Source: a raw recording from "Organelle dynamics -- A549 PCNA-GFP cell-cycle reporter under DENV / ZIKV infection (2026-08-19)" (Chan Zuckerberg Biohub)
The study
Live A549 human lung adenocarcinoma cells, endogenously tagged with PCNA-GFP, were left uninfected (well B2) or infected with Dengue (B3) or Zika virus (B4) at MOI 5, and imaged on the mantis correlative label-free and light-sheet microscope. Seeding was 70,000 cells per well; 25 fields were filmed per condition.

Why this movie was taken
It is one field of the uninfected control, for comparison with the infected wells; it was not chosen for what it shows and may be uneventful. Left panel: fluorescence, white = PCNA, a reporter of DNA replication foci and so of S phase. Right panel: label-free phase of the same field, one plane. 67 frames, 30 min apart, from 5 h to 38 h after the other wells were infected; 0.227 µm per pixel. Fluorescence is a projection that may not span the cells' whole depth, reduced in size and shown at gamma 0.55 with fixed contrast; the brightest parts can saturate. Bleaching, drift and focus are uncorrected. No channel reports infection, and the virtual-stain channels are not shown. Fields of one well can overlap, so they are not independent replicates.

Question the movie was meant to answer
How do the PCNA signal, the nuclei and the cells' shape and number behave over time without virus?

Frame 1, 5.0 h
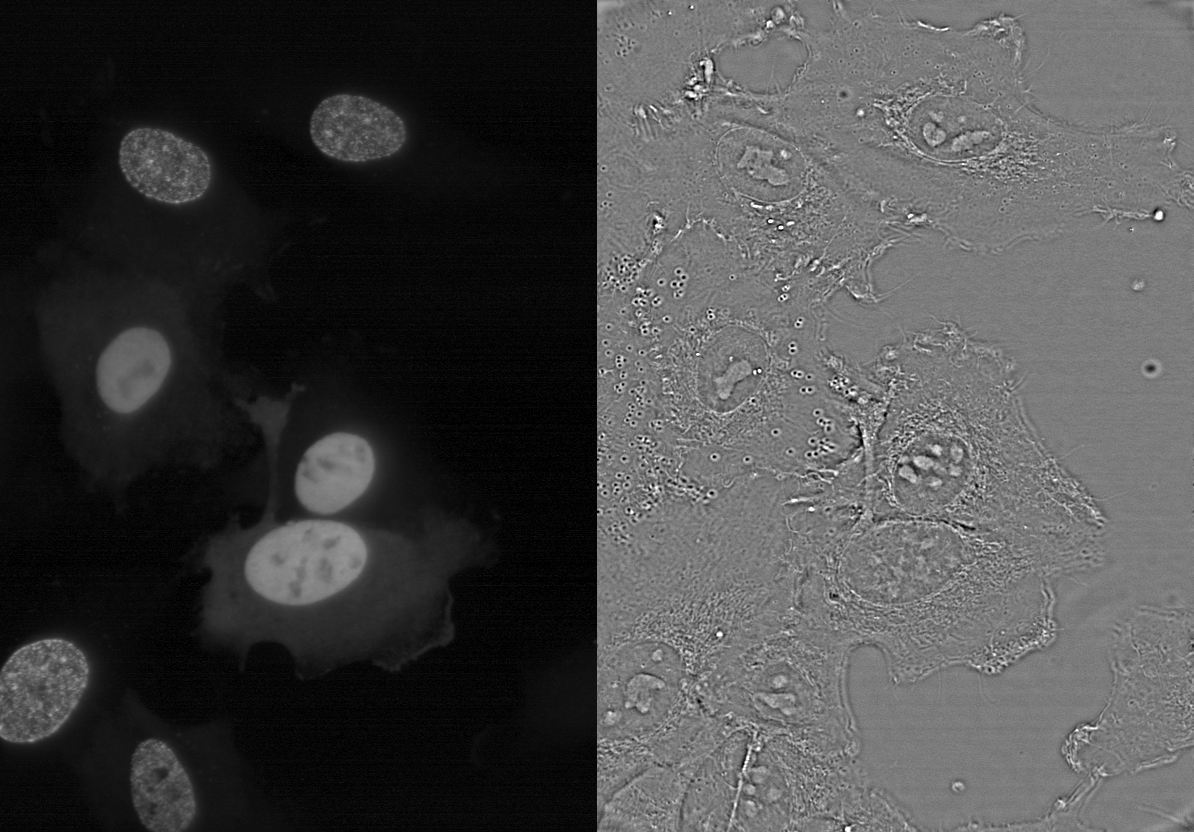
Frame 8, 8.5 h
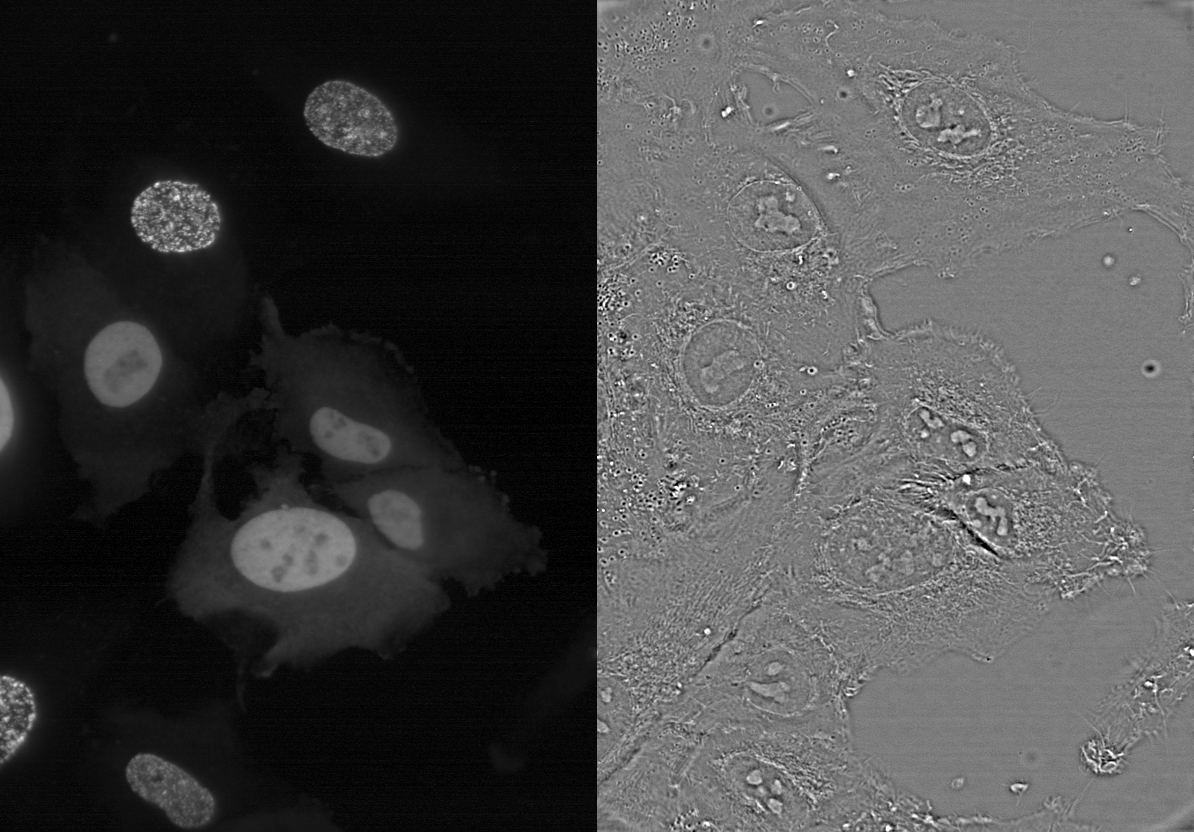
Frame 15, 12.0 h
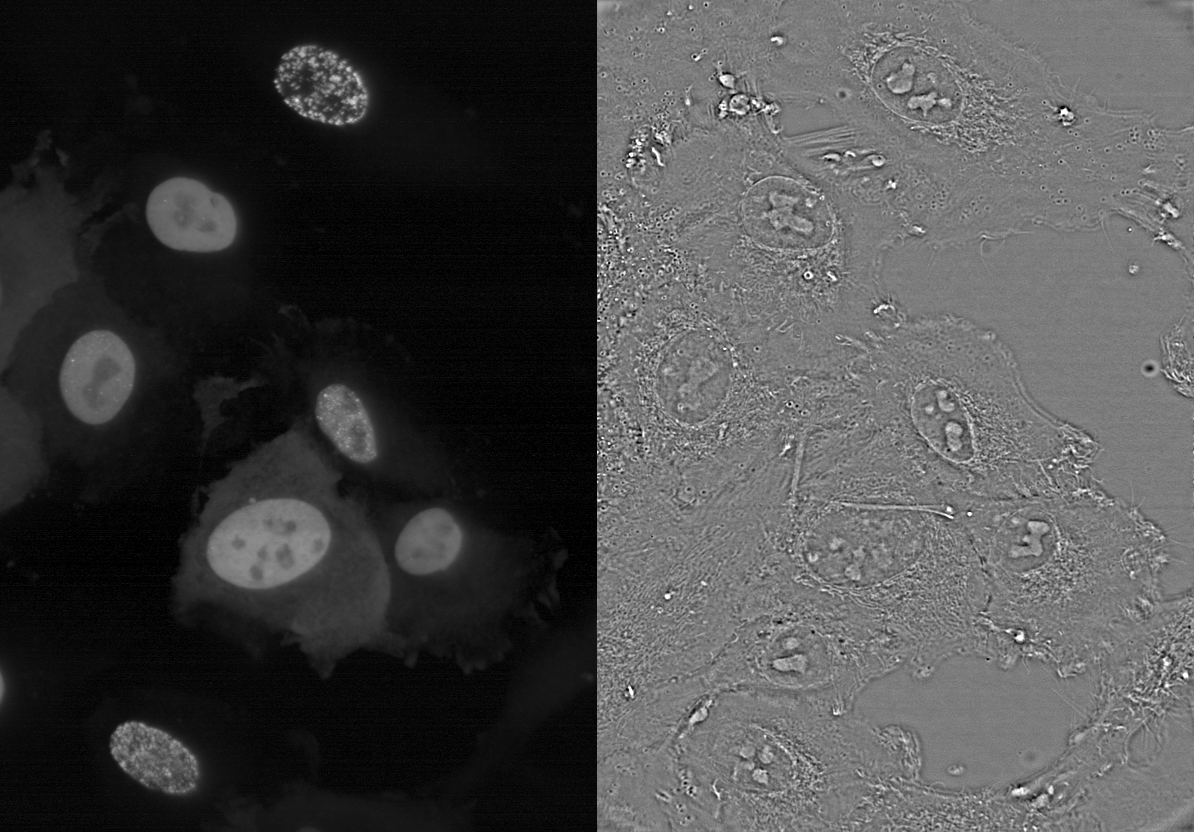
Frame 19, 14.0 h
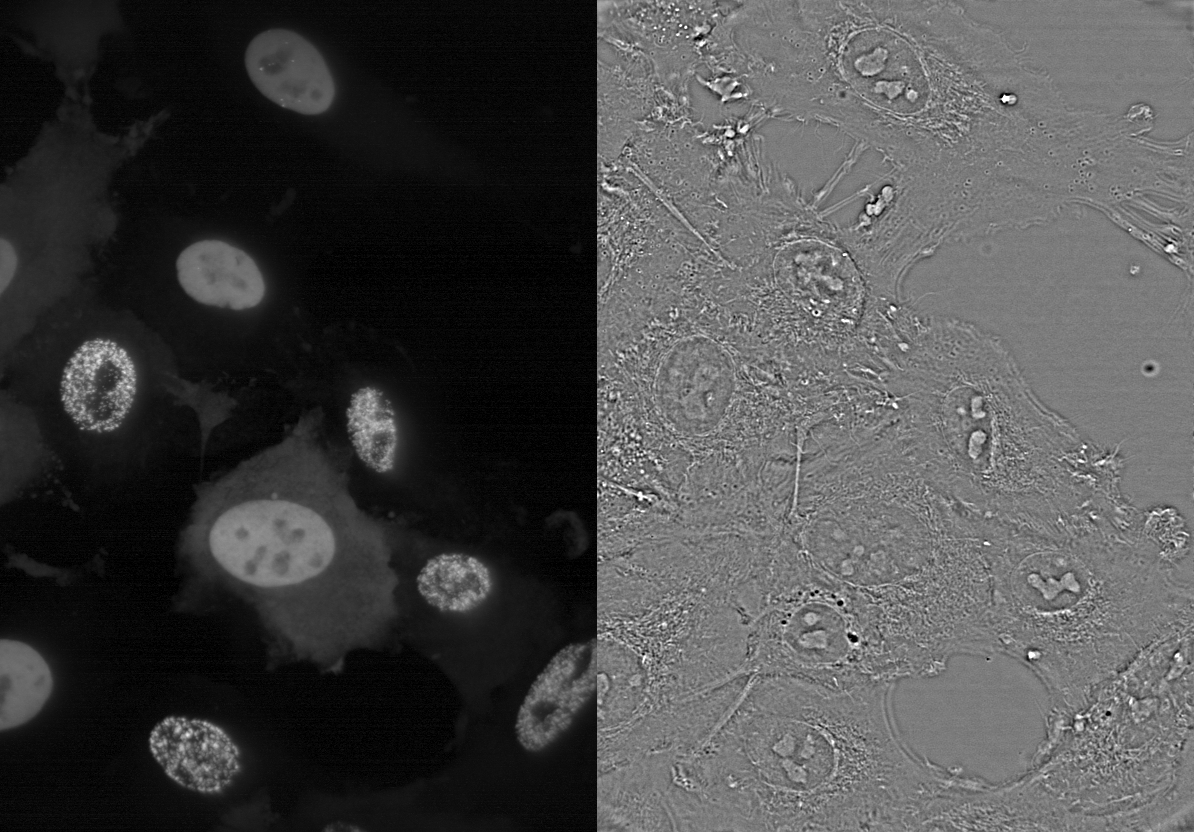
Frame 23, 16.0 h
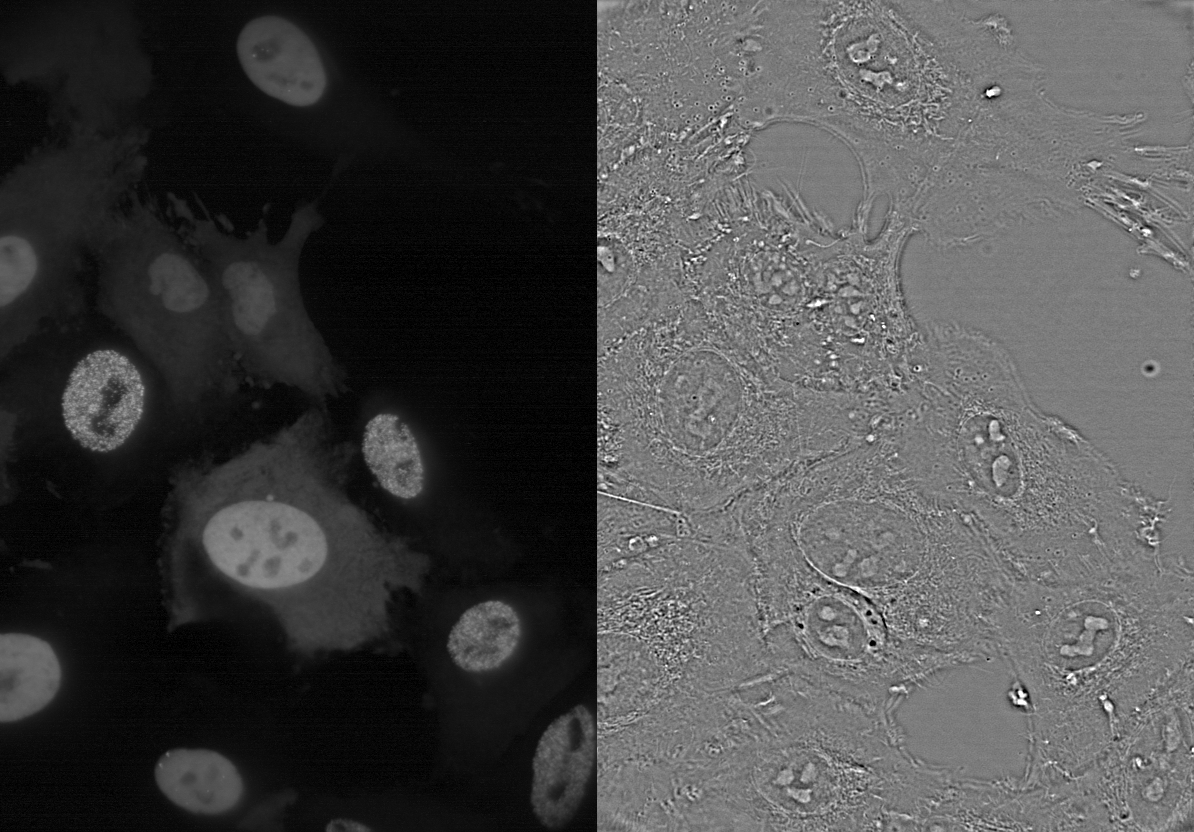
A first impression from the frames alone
A motile cell never replicates or divides for 33 h, and its nuclear PCNA fades while its cytoplasmic PCNA stays strong. Seen: the nucleus is smooth with several nucleolar gaps in every frame shown. It starts as one of the brightest smooth nuclei and ends dimmer than smooth neighbours such as the left-middle nucleus after 33 h. Its cytoplasm is more PCNA-rich than that of other interphase cells throughout, so nuclear-to-cytoplasmic contrast falls. The cell keeps ruffling and changing shape. Established: tagged PCNA falls as RPE-1 cells leave the cycle (PMC5464964). Inference: this may be cell-cycle exit, perhaps of a polyploid or p53-arrested cell, with loss of nuclear PCNA by reduced synthesis, turnover or weaker nuclear retention. A loss mainly from the nucleus would be more specific than a general fall in expression. Bleaching alone is unlikely because smooth neighbours did not fade similarly.

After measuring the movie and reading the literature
Non-dividing cell gradually loses nuclear replication protein PCNA
One uninfected lung-cancer cell neither copied its DNA nor divided in 33 hours of filming, while its replication protein PCNA fell by more than half in the nucleus but not in the cytoplasm; it may be leaving the division cycle, but it is one cell and two other non-dividing cells also dimmed by about a third.

In one uninfected A549 field, one large ruffling cell stays smooth for 33 h. Its texture index never leaves 0.040-0.046 in 67 of 67 frames, while isolated nuclei in the field have a median of 0.102, and it is not seen to round up. Neighbours go from the end of S phase to mitosis in roughly 4-12 h by eye, so this cell is arrested or very slow.

Its PCNA changes. Nuclear signal falls 58%, its integral 49%, while projected area grows 22%. The cytoplasm rises from 0.054 to 0.082 at 28 h and returns to 0.051, so N/C falls from 5.7 to 2.6, whatever background is used. The course is a slow loss, a plateau, then a faster loss after 23 h.

How unusual is that? The fade alone is not: two of two other well-tracked cells that stay smooth for 33 h lose 30-31% of nuclear integral, a poorly tracked third gains, and o5_bean fades 36% in 14 h. Matched-window neighbours fade less by median (-2 to -9% versus -8 to -23%), but by integral the left nucleus matches the target. Bleaching can therefore contribute up to about a third, though other cells gain signal under the same imaging. The N/C fall is more distinctive: of 11 other smooth runs, 7 rise, 1 is flat and 3 fall by 8-25%. Two hand-traced neighbours fall further, but on near-background cytoplasm.

The projection could have produced part of this. Its type and depth are unknown; nuclear signal tracks area over the movie (r = -0.91), though not frame to frame (r = -0.11), and nucleus and cytoplasm fluctuate together (r = 0.71). other4_right halves its signal while spreading. The rough whole-cell sum, near 3000 until about 32 h and then near 2000, only hints that redistribution comes before net loss.

The best reading is a cell leaving or stalled in the cycle with a G2-like starting amount of PCNA. Its starting integral, 2245, is at or above that of pre-mitotic neighbours. Falling PCNA on exit is known from live tagged cells (PMC5464964), as is spontaneous quiescence in A549 (PMC11876327). DNA content, p21, CDK2 activity and import were not measured, so cause, phase and ploidy are untested. High cytoplasmic PCNA is not a mark of arrest: an other3 cell with N/C 3.3-3.8 replicates normally.

The observation stands for one cell. What remains new is its falling N/C; the general claim is not supported.

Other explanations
1. Projection, flattening or cell geometry as the main cause; about 20%. For: nuclear signal tracks area over the movie (r = -0.91 on logs); frame-to-frame changes of nucleus and cytoplasm move together (r = 0.71), showing shared optical or depth fluctuation; other4_right halves its signal as it spreads. Against: frame-to-frame nucleus-area correlation is only -0.11; area grows 22% but the integral falls 49%; texture is constant. A max or partial-depth projection could still exaggerate the fall and the N/C change.
2. Ordinary cell-to-cell variation, with a high-cytoplasm cell in a slow cycle; about 15%. For: an other3 cell replicates with ring 0.06-0.08 and N/C 3.3-3.8; the label is uneven, since a cell without visible GFP divides beside the target. Against: does not explain the change within one cell.
3. Bleaching of a cell that does not renew its PCNA; about 10% as main cause, and up to a third of the signal as a contributor. For: the two 33 h smooth references lose 30-31% of integral. Against: the target loses more, with a plateau; its cytoplasm rises meanwhile; o3_lowright and o3_bilobed gain integral (+50%, +30%) under the same imaging.
4. Weaker nuclear retention: import decline or PCNA export; about 10% as primary cause. For: N/C halves; rough whole-cell signal does not fall until about 32 h. Against: that sum is approximate and projection-dependent; no import marker; nucleus and nucleoli look intact.

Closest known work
Nearest opened: PMC5464964. Endogenous mRuby-PCNA declines gradually over 48 h in single serum-starved RPE-1 cells, and with contact inhibition in non-transformed cells but not HeLa. Same: live tagged PCNA loss on exit. Different: induced, another cell type; no N/C time course in the passages read. What is left as new is only the falling N/C in one unperturbed A549 cell.
PMC11876327 (opened): A549 with mRuby-PCNA; spontaneous p21-dependent quiescence (about 21% lower CDK2 activity after mitosis); G0/G1 cells have least PCNA; p21-dependent G2 arrest after drugs. Different: arrest mostly in G1 or drug-induced.
PMC12316910 (opened): damage- or Nutlin-induced collapse of G2 to tetraploid G1 in RPE-1; induced.
PMC9511499 (opened): arrest map; PCNA falls in hypomitogenic arrest; G2 exit and mitotic skipping after etoposide; induced.
PMC5069676 (opened): CRM1-dependent cytosolic PCNA in proliferating HL-60R and AML cells; not a time course of arrest.
Abstract only: PMC8257587 (trafficking disrupted in replicative senescence), PMC5418196 (exit from G2 after damage), PMC6199859 and PMC3599314 (drug-induced polyploid or endoreplicating A549).

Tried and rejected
- First automatic segmentation took in cytoplasm after frame 45; replaced by an edge-scanning tracker. In the automatic linking of a check the target's run therefore ends at frame 47.
- Frame-duplication check: none flagged; saturation zero in most sampled frames, at most 0.02% of pixels.
- Defocus: texture constant.
- Background choice: does not change N/C, although the black floor is clipped in early frames.
- Bleaching as the whole cause: not supported, but no longer excluded as a contributor.
- 'Cytoplasm stays strong': it rises about 50%, then returns to its starting level.
- 'Bright cytoplasm marks arrest': rejected by a replicating other3 cell.
- Polyploidy from size: not supported by area alone.
- Whole-cell sum: fixed-threshold masks give about 2600-3500 to frame 55 and about 2000 at the end; relative masks cut off cytoplasm mid-movie and dip to 2437 at frame 31. Only suggestive.
- Traces left out or trimmed as references: o5_bean after frame 40 (leaves field), main_lowright frame 66 (mitosis); o4_giant is unreliable (edge, 58/67 frames).
- o5_bean in frames 12-40, before it leaves, faded 36% while the target fell 7%: a case against the target's fade being unusual.

